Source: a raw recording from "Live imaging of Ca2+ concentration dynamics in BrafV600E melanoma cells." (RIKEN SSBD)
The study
The authors ask what triggers transient calcium rises in mouse tumour cells, which they use as a proxy for prostaglandin E2 secretion. The collection includes two-photon movies of tumours in living mice under different conditions, recordings of cultured cells, and whole-mouse bioluminescence.

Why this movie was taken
It is a baseline recording before any treatment, apparently replicate 2 from the file name; the later treatment is not named in its caption. A subcutaneous tumour of parental BrafV600E melanoma cells expressing GCaMP6s is imaged through a skin flap in an anaesthetised mouse. Tumour age is not recorded (usually 3-5 days after implantation). Green is GCaMP6s, brighter when cytosolic calcium rises; steady brightness can also reflect expression level or autofluorescence. Blue is second-harmonic signal, mainly collagen. Channel identities are inferred. Single optical plane, 0.552 µm per pixel (field about 283 µm wide), 151 frames, one every 6 s, 0 to 901 s. No stimulus or drug is recorded. Frames are lightly smoothed, with fixed contrast. Tissue motion and focus drift are not corrected, so shifts, streaks or brightness changes may come from movement.

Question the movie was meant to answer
Without treatment, do tumour cells in the living animal show changes in calcium signal over 15 min, and if so, where, how often and for how long?

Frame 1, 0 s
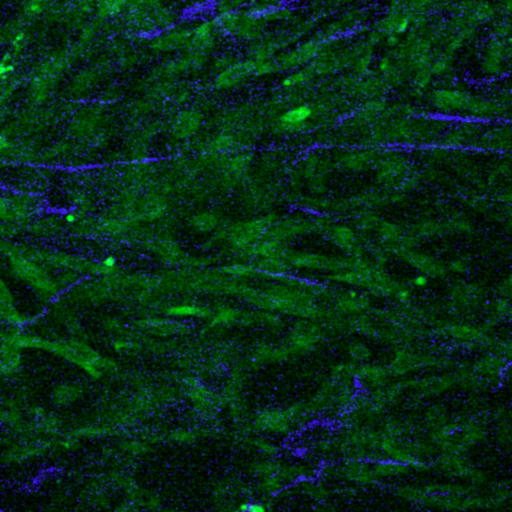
The tumour is a crowd of BrafV600E melanoma cells in living skin, mostly resting at low cytosolic calcium as the recording opens. Elongated, spindle-shaped cells lie roughly parallel in loose bundles, threaded by thin collagen fibres of the host matrix. The dark gaps between them probably hold vessels, unlabelled host cells or matrix that gives little second-harmonic signal.

Cells in general hold cytosolic calcium near 100 nM by pumping it out or into the ER. A receptor ligand, such as ATP from a damaged neighbour, can open IP3-gated ER stores, and entry across the plasma membrane can prolong the rise. In many cells, calcium activates cPLA2, which frees arachidonic acid for COX enzymes to make prostaglandin E2; hence the authors' use of calcium transients as a proxy for its secretion. This untreated recording asks how often such rises occur spontaneously.

GCaMP6s is dim across most cells, but an oval cell and a slender spindle cell stand out, as does a long process at the tumour's left side. They may be caught mid-transient or simply express more sensor; only a rise and fall would tell. The compact round spots, about 4–5 µm across, are smaller than whole cells and are probably cell fragments or autofluorescent debris.

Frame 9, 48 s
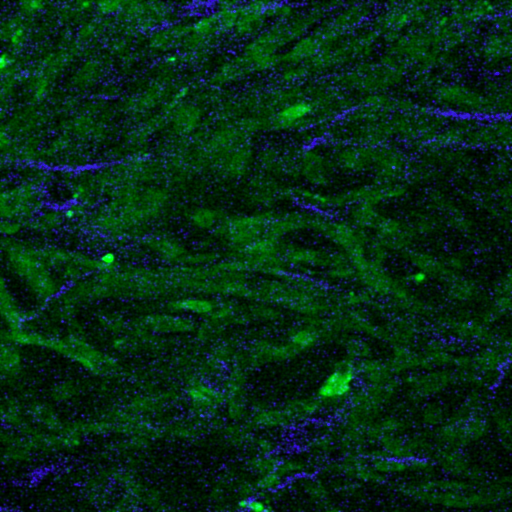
One tumour cell, at the edge of a dark, unlabelled gap, fires the first clear calcium rise of the recording, with no treatment given. Its GCaMP6s signal is indistinguishable from the dim surroundings at 30 s, bright through the roughly 17 µm cell body by 42 s, and still high at 48 s. A rise this fast fits calcium released from the ER through IP3 receptors, and store-operated entry could be holding it up, though neither is measured here. Some focus drift is evident in the collagen, but neighbouring cells and fibres keep their places, so a cell merely drifting into the plane is less likely.

Adjacent cells stay dim, so the rise has not spread by 48 s; the trigger is probably very local or internal to this cell. The slender cell and the long process remain visible, while the oval cell dims gradually, by about a third over 48 s. So slow a loss fits a strongly expressing cell drifting out of the plane, or a slow fall in calcium, better than a brief transient.

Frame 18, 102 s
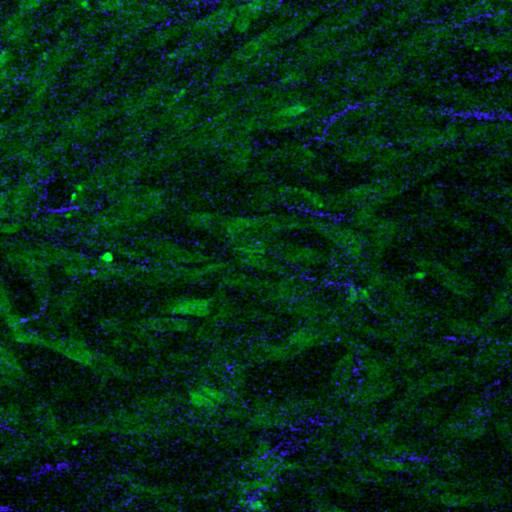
The tumour cell at the edge of the dark gap completes its calcium transient: it holds a high plateau, then clears the calcium. GCaMP6s stays bright through 72 s, is clearly weaker at 84 s, and is close to the level of its neighbours by 96 s. With the onset between 30 and 42 s, the rise lasts roughly a minute or less. A plateau of at least 30 s suggests continued ER release or store-operated entry balancing removal; the fall probably reflects SERCA and plasma membrane pumps winning once that supply stops. GCaMP6s itself unbinds calcium within a few seconds, so the sensor alone would not hold the signal so long. The cell's faint outline still lines the gap at 102 s, arguing against it having simply left the plane.

The cell across the gap and the slender spindle cell brighten modestly by 96–102 s. Both could be starting weaker rises, but the spindle cell also looks wider, so tissue movement may contribute.

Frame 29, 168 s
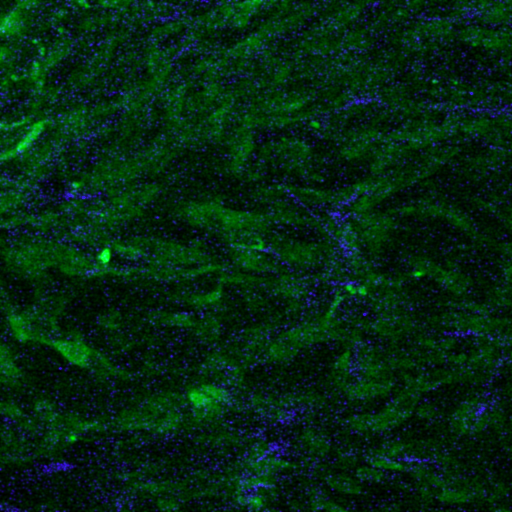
A second tumour cell, an elongated one in the upper-central tissue, completes its own calcium transient without treatment. Its GCaMP6s rises between 102 and 114 s, stays high from about 126 to 144 s, weakens by 156 s and is nearly back to its surroundings at 168 s, when a faint body still occupies the place. This rise of about a minute or less, with a sustained phase, resembles the first, so both cells may use a similar release-and-clearance cycle. Its immediate neighbours do not light up in sequence, giving no sign of a spreading wave.

Near the left edge of the upper tissue, a thin process brightens from 126 s, and an adjacent slender cell or process becomes bright only at 168 s. That could be a third rise beginning, but tissue shift at 168 s makes this provisional.

The spindle cell's earlier brightening now looks more like movement through the plane: its signal and width repeatedly change together.

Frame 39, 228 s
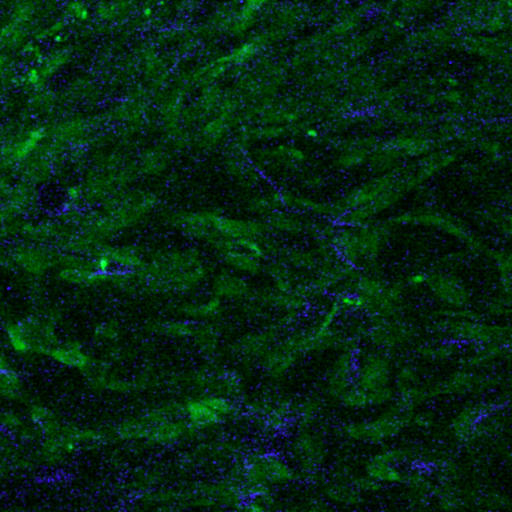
The slender cell near the left edge of the upper tissue keeps its calcium signal raised for at least a minute, without a clear return to rest. Its GCaMP6s peaks near 186 s and is lower at 204 s, but then swings up and down and is still well above its starting level at 228 s. Pumps may be lowering the calcium while release or entry continues; much of the swing probably comes from movement, because the cell broadens and blurs and a collagen fibre in the central tissue comes into view by 216–228 s. A spontaneous rise is therefore possible, but its end is not established. Nearby cells do not fire in sequence, again giving no sign of a wave.

An elongated cell in the uppermost tissue brightens modestly at 198 s and remains somewhat brighter at 228 s, possibly a weak rise or a change of plane. The oval cell that was bright at the start has faded to near its surroundings. It lost signal steadily over minutes as the tissue around it drifted, so slow passage out of the plane explains it better than the end of a calcium transient.

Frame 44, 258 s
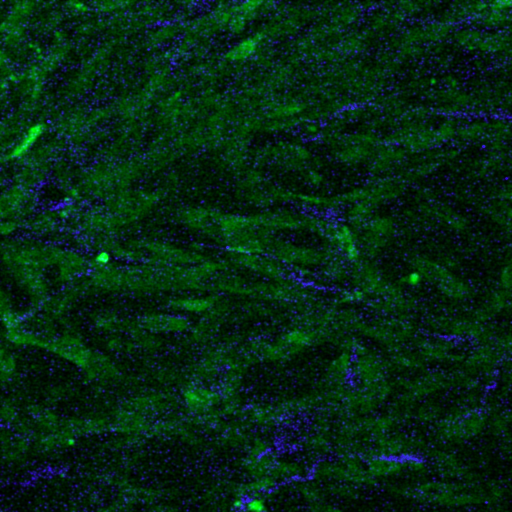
No tumour cell shows a convincing new calcium rise over these 30 s; the tissue itself moves. At 246 s the collagen fibres and cell outlines change together, at 252 s they largely return to their 240 s arrangement, and at 258 s another set of cell profiles and fibres appears. Such reversible, field-wide change points to different depths being sampled, probably from breathing or muscle tone in the anaesthetised mouse. Calcium signalling would instead change individual cells without displacing the matrix.

The slender left-edge cell is narrow and bright again at 258 s. It had stayed above its starting level since 168 s, so the brightening probably reflects a better-centred view of a cell whose calcium was already raised, rather than a second rise. The oval cell from the opening is just coming back into view, again a sign of depth. The two earlier completed transients remain the best supported.

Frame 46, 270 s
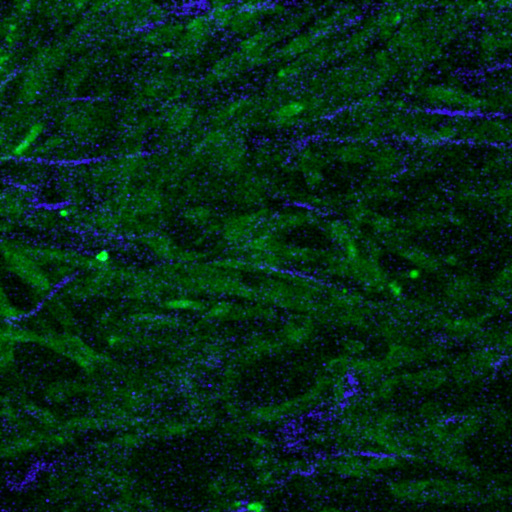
No tumour cell shows a clear calcium transient over these 12 s; tissue motion carries the imaged plane to another depth. Long collagen fibres sharpen beside the slender left-edge cell and across the upper right tissue by 264 s and remain at 270 s, while many cell profiles change with them. Unlike the brief excursion at 246 s, this shift has not reversed, and it brings back an arrangement of cells and fibres much like that of the first minute.

The oval cell from the opening therefore reappears in the upper-central tissue, while the elongated cell above it fades. This swap is what a change of depth would give, and it shows that the oval cell had drifted out of view. The left-edge cell is still bright at 264 s but dimmer and shorter at 270 s. Pumps could be lowering its calcium, but its loss of length fits the cell leaving the plane equally well.

The large dark gap in the lower central tissue persists, now bordered below by a curved, elongated cell. It therefore probably spans several micrometres in depth, as a vessel or a pocket of unlabelled tissue would.

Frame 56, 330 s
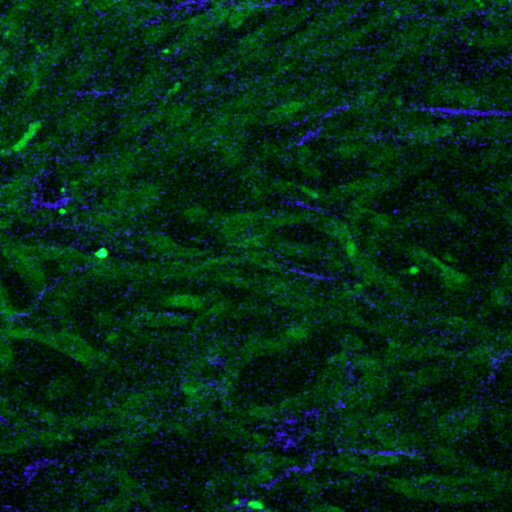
An elongated tumour cell in the upper-central tissue goes through a spontaneous calcium transient, the clearest since the second. Its GCaMP6s jumps between 270 and 282 s, lights a longer stretch of the spindle at 288 s, stays high at 300 s, weakens by 312 s and nearly matches its surroundings by 318–330 s. The abrupt onset and decline within about 50 s repeat the earlier pattern, probably store release followed by pumping once supply stops. Collagen nearby sharpens and fades over the same period, so depth may shape the apparent spread and fall. However, the small oval cell alongside stays visible and changes little, making motion alone unlikely. That neighbour does not fire, again arguing against a wave. This is a third responder: it lies about 30 µm from the small cell that fired at 114 s, which stays dim.

The slender left-edge cell dims at 282 s and recovers by 288 s as the fibres shift, favouring movement. At 330 s, a cell with a thin process brightens beside a round spot on the right; it could be starting a rise or entering the plane.

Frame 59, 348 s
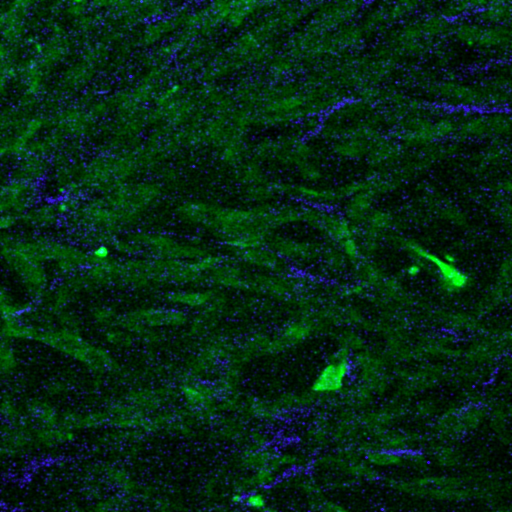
Two tumour cells about 90 µm apart enter calcium rises without treatment, and one of them is probably firing for the second time. The cell on the right side of the large dark gap is a faint profile at 342 s and fills with signal by 348 s. It occupies the same edge of the gap, beside the same collagen strand, as the first responder, which fired just over five minutes earlier. So fast an onset within an outline already visible fits regenerative release from ER stores, probably through IP3 receptors, and the long silence could be the time needed to refill stores and reset those receptors.

The cell with a thin process on the right climbs over roughly 12 s: GCaMP6s strengthens at 336 and 342 s, in body and process together, and stays high at 348 s, so the brightening at 330 s was the start of a true rise. This cell stayed dim when the gap-edge cell first fired, and the cells between them stay dim now, so coupling of the two is unlikely to be obligatory; coincidence or a shared diffusible signal remains possible.

The left-edge cell fades almost to its starting level while the tissue around it holds its arrangement, so its calcium is probably being cleared at last.

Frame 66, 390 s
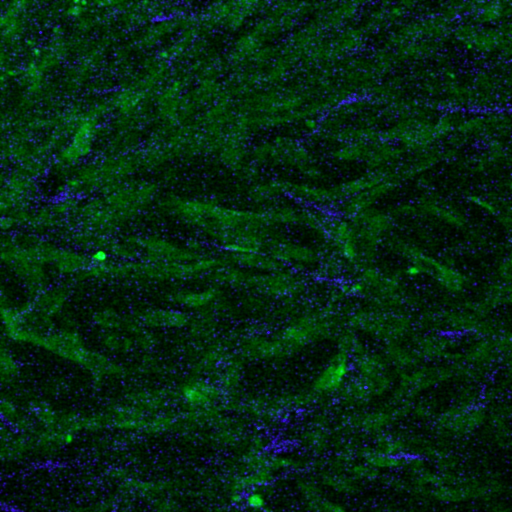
The two tumour cells that fired together are now clearing their calcium, each at its own pace. The cell with the thin process holds its GCaMP6s high through about 366 s, has lost half of it by 378 s and is close to its surroundings at 390 s, body and process fading together. Its outline and the neighbouring round spot remain, so pumping is likelier than loss of focus. At about a minute from onset, its rise resembles the earlier ones despite the slower start.

The gap-edge cell holds its peak brightness through 384 s, although the bright area narrows toward the collagen strand, and falls only at 390 s. Its high phase of about 45 s is somewhat longer than in its probable first rise. Continued calcium entry or slower removal could prolong it; uneven cell thickness could explain the brighter side.

Cells between them stay dim. The left-edge cell is now dark in tissue much like that in which it was bright, which supports real clearance. A broad cell in the upper-left tissue brightens only at 390 s; other profiles also change, so a new rise there is provisional.

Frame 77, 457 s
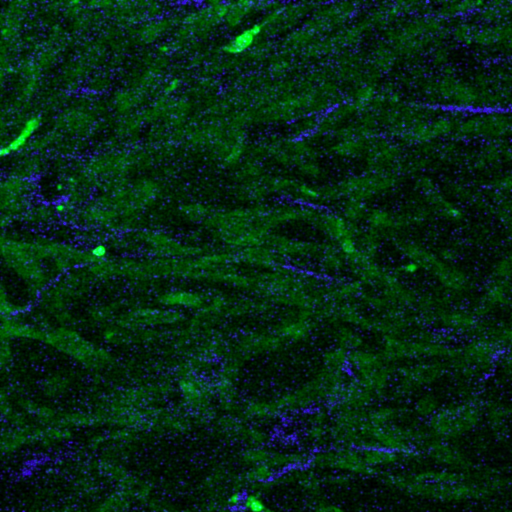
Three tumour cells complete or nearly complete calcium rises and two more appear to start, so spontaneous activity remains scattered. The broad upper-left cell, provisional at 390 s, now looks like a true responder: its GCaMP6s peaks near 402 s, weakens by 420 s and nearly matches its surroundings by 438 s, while the collagen nearby keeps its arrangement. The small upper-central cell that fired at 114 s fires again in the same place, a little under five minutes later: it rises between 396 and 402 s, holds a plateau through about 432 s, is still well raised at 444 s and is mostly cleared by 457 s. Repeat firing by the same cell suggests a slow recovery step, such as store refilling, or an intermittent local stimulus. The gap-edge cell clears by about 408 s and its faint profile remains, as expected if pumps emptied the cytosol once supply stopped.

At the top, an elongated cell brightens from 432 s; the left-edge cell, dark since about 354 s, brightens from 438 s, within seconds of it. Both start while most neighbouring profiles hold still, favouring calcium rises. By 457 s, however, collagen fibres sharpen across the tissue, so their further brightening, and the small cell's last fading, may partly reflect depth. Intervening cells stay dim, again giving no sign of a wave.

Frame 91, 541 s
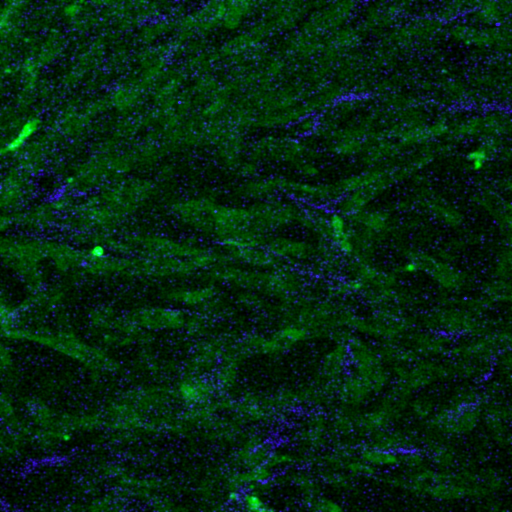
A newly active tumour cell between the top responder and the left-edge cell completes a spontaneous calcium rise as the top cell finishes its own. The top cell's GCaMP6s stays high through 487 s, is weaker by 499 s and is near its surroundings by 511 s, a rise of a little over a minute. The new cell, only a faint profile at 457 s, brightens by 463–469 s, strengthens to a high level at 499–511 s, weakens by 529 s and is faint again at 541 s. This stepped climb could reflect gradual or repeated ER release before pumping prevails. Its onset lags the top cell's by roughly 30 s, but the cells lie about 75 µm apart with dim cells between, so independent triggers remain likelier than a relay.

The left-edge cell stays bright for nearly 100 s, a second prolonged phase after a dark interval. High expression would not switch off and on, so sustained calcium, perhaps held up by store-operated entry, is now the better reading. A small lobed cell or fragment at the right is a faint profile at 505 s, fills with signal by 517 s, holds it through 535 s and is dimming at 541 s. The cells and fibres around it keep their places, so it is probably another calcium rise.

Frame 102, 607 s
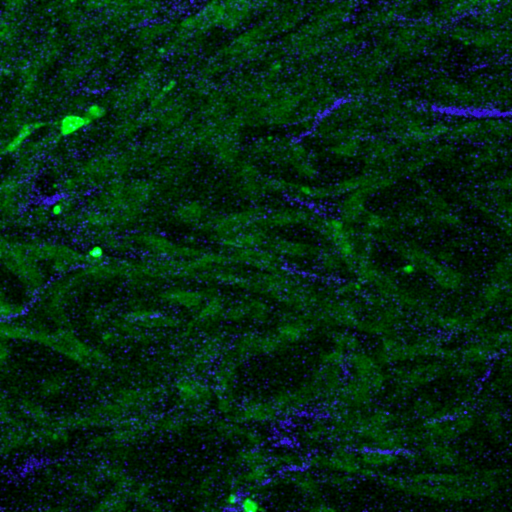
One tumour cell ends a rise, the left-edge cell begins to clear, and a third cell fires by the end of this minute. The lobed cell at the right loses its GCaMP6s by 553–559 s while the neighbouring cells and collagen stay in place, so pumps probably ended a true transient lasting roughly 40 s. From then to about 589 s no new rise begins, so firing is irregular. The left-edge cell holds its signal through 571 s, more than two minutes after onset, and then weakens, as a prolonged calcium elevation would.

Beside it, a faint elongated profile appears by 595 s. Its small lobe brightens first, at 601 s, and an intensely bright body about 12 µm across fills by 607 s. This body's place had been dark in tissue arranged much as at 595 s, so a fast calcium rise, probably ER release, is the likelier explanation. Collagen fibres sharpen in the upper right at 607 s, so depth may add to the final brightness. A thin process links the left-edge cell's tip toward the new responder; they could be parts of one cell or touching neighbours, but one is dimming as the other fires, which favours two cells.

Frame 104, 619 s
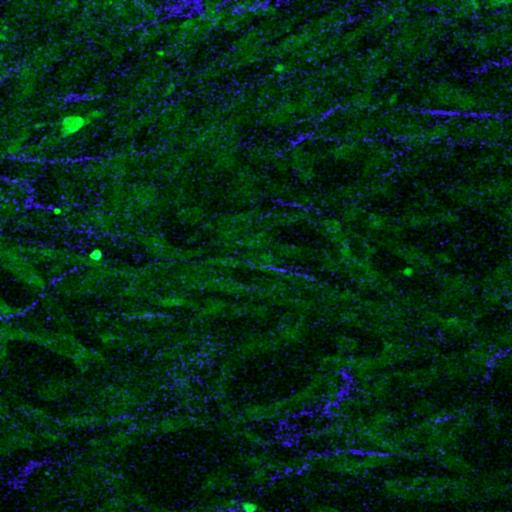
The compact cell holds its calcium high over these 12 s, while the neighbouring left-edge cell goes dark. At 613 s a thin process runs from the left-edge cell up to the compact body, with the small lobe on the opposite side, so the two are either touching neighbours or parts of one branched cell. The left-edge cell stayed bright for over two minutes while the body's place was dark, and the body is bright now that the left-edge cell has dimmed. Separate calcium timing favours two cells, possibly in contact; slow clearance in one and release in the other would then be independent events, or a local handover that these frames cannot prove.

By 619 s the process and lobe have faded while the body stays bright, and a long collagen fibre has appeared just below as fibres across the field rearrange. Thin parts slipping out of the plane probably explain this last change, although the left-edge cell had been declining since before 583 s, so pumping contributes. Surrounding cells remain dim, so there is still no sign of spread.

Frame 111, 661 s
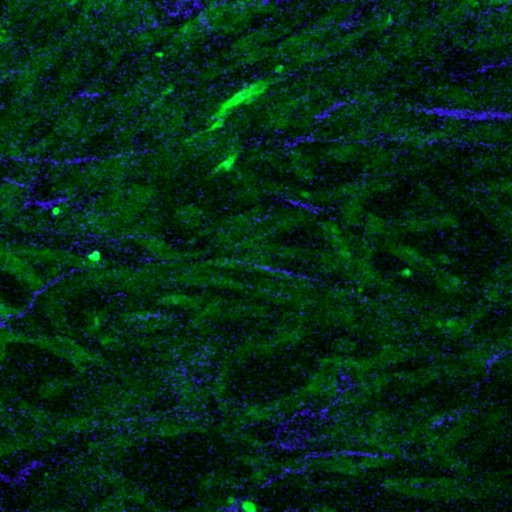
Two neighbouring upper-central tumour cells, both of which have fired before, enter calcium rises again as the compact body clears its own. The elongated cell starts at 637 s as a faint streak, and its GCaMP6s strengthens along the body and tapering process through 661 s, suggesting progressive or repeated ER release. It occupies the same place as the spindle that fired near 276 s, about six minutes earlier. The small angular cell just below, inconspicuous at 637 s, is bright by 649 s and stays so; it lies within about 7 µm of the small cell that fired near 114 and 400 s and is probably that cell, although the plane has shifted. Less than 20 µm separates the pair, so a shared local trigger, such as ATP, or cell-to-cell signalling is possible. Yet neither of the small cell's earlier rises, nor the elongated cell's, was joined by the other, so any coupling is not obligatory and coincidence remains plausible. Fibres shift somewhat, but most surrounding profiles persist, so depth alone is unlikely.

The compact body stays bright through 631 s, drops sharply by 637 s and is barely visible by 655–661 s. Its round outline initially remains beside a stable collagen fibre, so pumps clearing calcium are likelier than focus loss. Its rise lasted under a minute.

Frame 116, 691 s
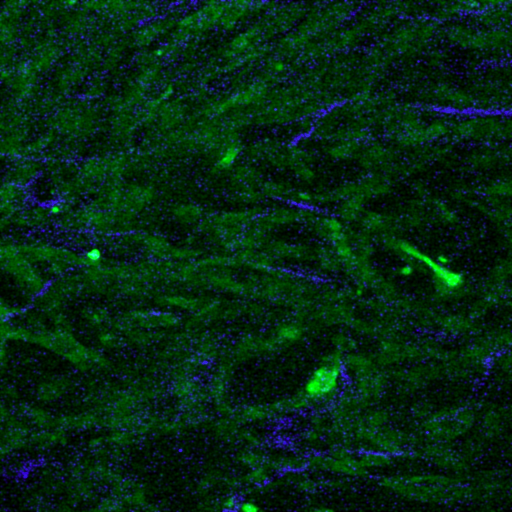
The gap-edge tumour cell is probably firing for the third time, and the right-hand cell for the second, further evidence for recurrent firing without treatment. The gap-edge cell's GCaMP6s jumps between 661 and 667 s beside its collagen strand and stays high through 691 s. Its onsets, near 42, 348 and 667 s, are spaced by just over five minutes each time. The right-hand cell begins brightening at 673 s and is strong in body and process by 679 s, a little over five and a half minutes after its first rise. Both filled outlines already faintly visible, favouring calcium release over movement. Such regular spacing could reflect store refilling and IP3-receptor recovery within each cell, or an intermittent external trigger. The right-hand cell led last time, the gap-edge cell leads now, and the gap-edge cell's first rise had no partner, so a fixed relay is unlikely. Two similar private rhythms would be enough to bring them together twice; a shared diffusible signal remains possible.

The elongated upper-central cell weakens from 679 s and nearly matches its surroundings at 697 s, as pumps would restore it. Its angular neighbour dims only partly, so even if they shared a trigger, each cell ends its rise separately.

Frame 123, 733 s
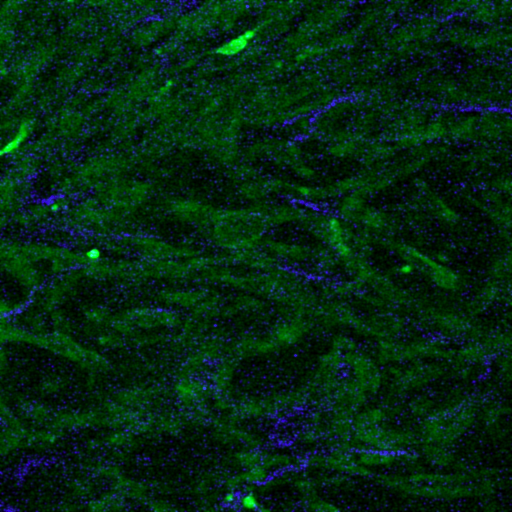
The gap-edge and right-hand tumour cells complete their latest rises in the order they began, as pumps outpace calcium supply. The gap-edge cell is falling by 709 s and has nearly matched its surroundings by 721 s; the right-hand cell is still high at 709 s and fades later, leaving a faint body and process at 733 s. The collagen strand and that remaining outline argue against loss of focus. Each rise again lasts about a minute, so duration seems fairly reproducible in these cells even though onset order is not. The small angular cell also clears by about 709 s, well after its former partner.

Two cells that fired before then start again. The top cell brightens at 727 s within a profile already faintly visible and strengthens through 733 s; the left-edge cell, dark since about 619 s in tissue matching that of its earlier bright phase, is bright at 727 s. Both last rose together near 450 s, so they again start within one frame of each other, about four and a half minutes later. More than 100 µm of mostly dim tissue separates them, so a relay is unlikely; a shared diffusible signal, or two private rhythms of similar length, could explain the match.

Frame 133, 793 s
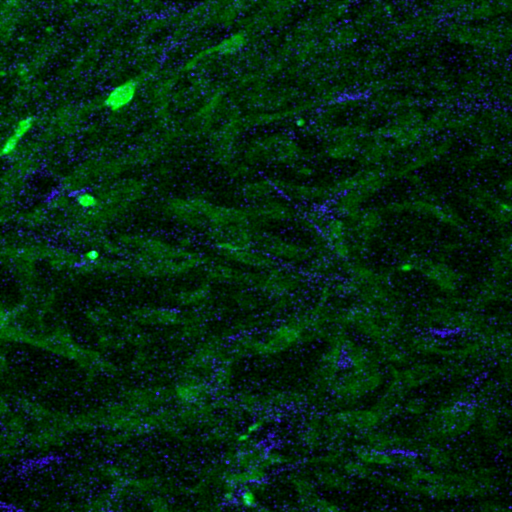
The oval cell between the top and left-edge cells fires again while the top cell clears its calcium, so untreated activity continues as staggered, single-cell rises. The oval cell is a faint profile at 775–781 s and fills with GCaMP6s by 793 s, in the place where it fired just over five minutes earlier. An outline visible beforehand favours rapid ER release, probably through IP3 receptors, over entry into the plane.

The top cell stays high through about 763 s, then weakens from 769–775 s. Its body and process remain visible at 793 s, as expected if pumps are outpacing supply, about a minute after onset. The left-edge cell is still bright after more than a minute; as in its earlier phases, its calcium stays raised longer than in the other responders, perhaps through store-operated entry.

The top and oval cells repeat the pair active around 450–540 s, in the same order but with a lag of about a minute instead of half a minute, which argues against a fixed relay. A compact body about 8 µm long beside left-hand collagen brightens from 781 s. The tissue around it keeps its arrangement, so this is probably another true rise, in a small cell or cell fragment.

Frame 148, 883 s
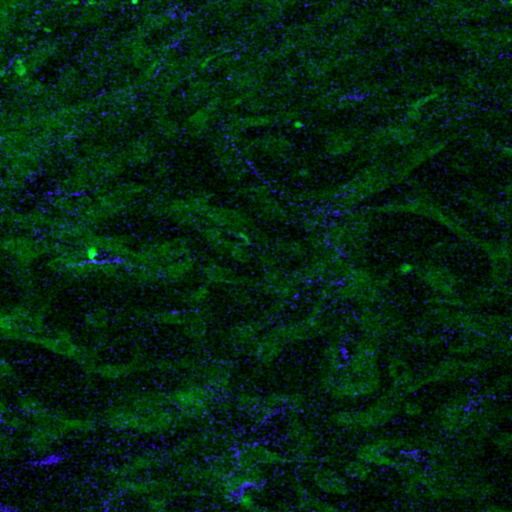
Three tumour cells in the upper-left tissue clear their calcium one after another, and only one brief, partly hidden rise follows, so the region returns to rest. The oval responder holds GCaMP6s high through 835 s, is weaker by 841 s, leaves a faint body at 853 s and is lost in its surroundings by 865 s. This decline about a minute after onset repeats the usual pattern, probably pumps outpacing ER release and calcium entry.

The compact body beside collagen stays bright through 829 s, then is faint by 841 s while its fibre and the round spot below remain, so its rise was real and lasted about a minute. The persistently bright spot behaves more like debris or autofluorescence.

The left-edge cell stays high until about 847 s, fades through 865 s and is indistinct at 883 s. Its third bright phase thus lasted a little over two minutes, like its second, so long elevations seem characteristic of this cell, perhaps sustained by store-operated entry, although depth may contribute to the final loss. Near the top of the left margin, a cell only partly in view brightens abruptly at 847 s and fades by about 871 s; it may have fired briefly, but its place at the margin keeps this provisional.

